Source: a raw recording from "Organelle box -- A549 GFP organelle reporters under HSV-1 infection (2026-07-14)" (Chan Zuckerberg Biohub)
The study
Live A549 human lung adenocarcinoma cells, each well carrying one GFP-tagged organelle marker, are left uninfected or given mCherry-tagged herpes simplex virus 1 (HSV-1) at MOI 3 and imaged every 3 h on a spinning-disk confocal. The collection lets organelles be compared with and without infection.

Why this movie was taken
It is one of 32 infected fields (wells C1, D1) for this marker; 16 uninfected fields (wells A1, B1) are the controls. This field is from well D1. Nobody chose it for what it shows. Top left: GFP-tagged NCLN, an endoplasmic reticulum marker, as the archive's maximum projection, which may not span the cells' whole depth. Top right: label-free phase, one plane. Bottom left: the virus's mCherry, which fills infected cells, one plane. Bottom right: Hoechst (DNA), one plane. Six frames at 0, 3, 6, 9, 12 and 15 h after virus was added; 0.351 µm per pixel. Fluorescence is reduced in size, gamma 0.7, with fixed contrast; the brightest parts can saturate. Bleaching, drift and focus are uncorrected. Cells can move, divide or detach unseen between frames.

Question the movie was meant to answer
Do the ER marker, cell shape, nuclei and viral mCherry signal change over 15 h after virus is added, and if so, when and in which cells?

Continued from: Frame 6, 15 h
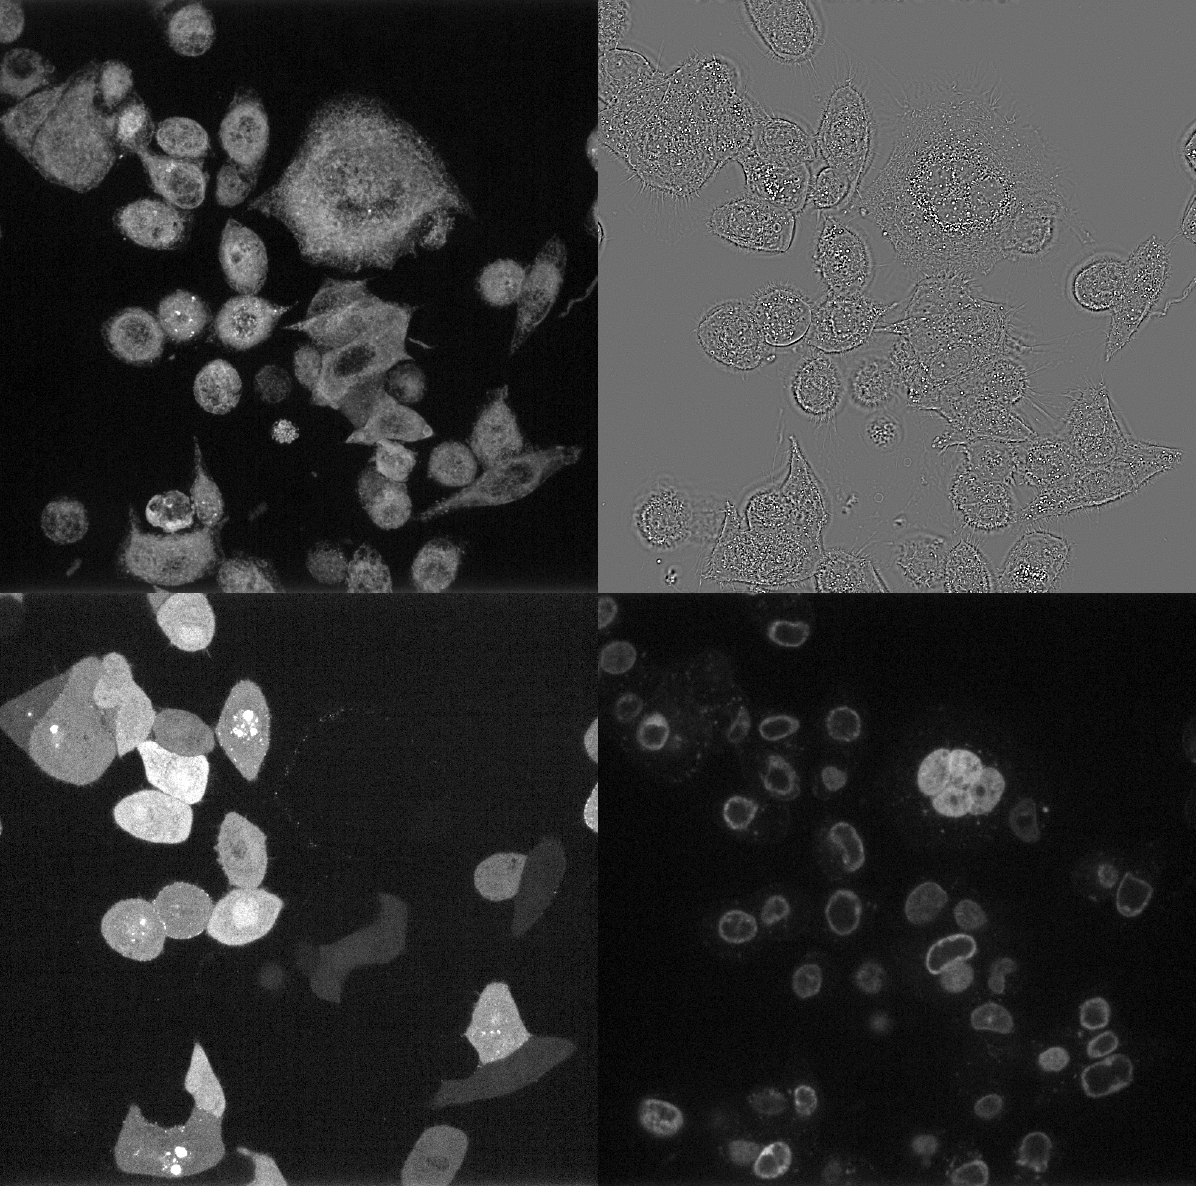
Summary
HSV-1 uses the nucleus to copy its DNA and the ER to make its glycoproteins. At 0 h these A549 cells formed a patchy sheet with NCLN-marked ER filling the cytoplasm and textured nuclei. By 3 h many cells had rounded or parted, while faint mCherry marked only three. By 6 h at least two of those had brightened strongly and respread, and faint signal appeared in already contracted central and lower-right cells. Rim-stained nuclei were clear in at least three positive cells at 6 h and in most clearly positive cells by 9 h, fitting replication compartments that push host chromatin outward. Through 12 and 15 h, early cells brightened, some with mCherry strongest over the nucleus, and new cells became positive. This staggering probably reflects cell-to-cell differences in viral dose, entry and onset, though secondary spread is possible. NCLN persisted in positive cells, which mostly stayed attached. The clearest collapse, at 15 h, was in a cell without detectable mCherry. The giant multinucleate cell withdrew its ER edge, partly respread it, and stayed negative.

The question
Largely yes, with limits. Viral mCherry clearly changes: faint in three cells at 3 h, stronger and wider at 9 h, and in most cells by 15 h; three uninfected fields never show cell-filling signal. Nuclei also change: one hint of a ring at 3 h, clear rims at 6 h, and rims in most clearly positive cells at 9–15 h, while many negative nuclei keep their texture. Uninfected fields keep textured nuclei and still show mitotic figures at 12 and 15 h; none is seen here. Cell shape changes by 3 h. Cell cover falls from 57% to 32% of the field by 15 h, and two other infected fields behave alike, whereas three uninfected fields spread from 53–60% to 73–78%. Contraction thus follows virus addition, not routine imaging. It occurs in negative cells too and is sometimes reversible, so early infection cannot be separated from an effect of the inoculum cell by cell. The ER marker thickens or clusters as cells round. Its median brightness falls about 40%, but also 20–30% in uninfected fields, so bleaching or another shared effect could explain at least half; the negative giant cell dims as well, so the remainder is not proof of viral ER loss.

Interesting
1. Chromatin margination can precede reporter signal: a small upper-sheet cell has a rim nucleus at 9 h but no detectable mCherry until 12 h, and the large upper cell at 9 h and the broad central-right cell at 12 h have rims with faint mCherry. Viral DNA replication may outpace reporter accumulation. Moderately sure; staining for ICP8 or EdU-labelled DNA, with more frequent imaging, would test it.

2. The giant cell shows no cytoplasmic mCherry and keeps its nuclear cluster through 15 h, despite its large surface. It may resist infection, dilute the reporter or have escaped by chance. Low confidence from one cell; score many polyploid cells for ICP4 and viral genomes. The mCherry dots along its margin at 15 h could be adsorbed virus or debris; capsid staining would help tell.

3. Bright mCherry puncta grow in the spindle cell beside it from 9 to 15 h and appear in only some positive cells; in one central cell they are bright at 9 and 12 h but gone from the plane at 15 h. They may be lysosomal or aggregated reporter. The puncta are clear, their identity unknown; LAMP1 co-staining and a virus with a different fluorophore would test it.

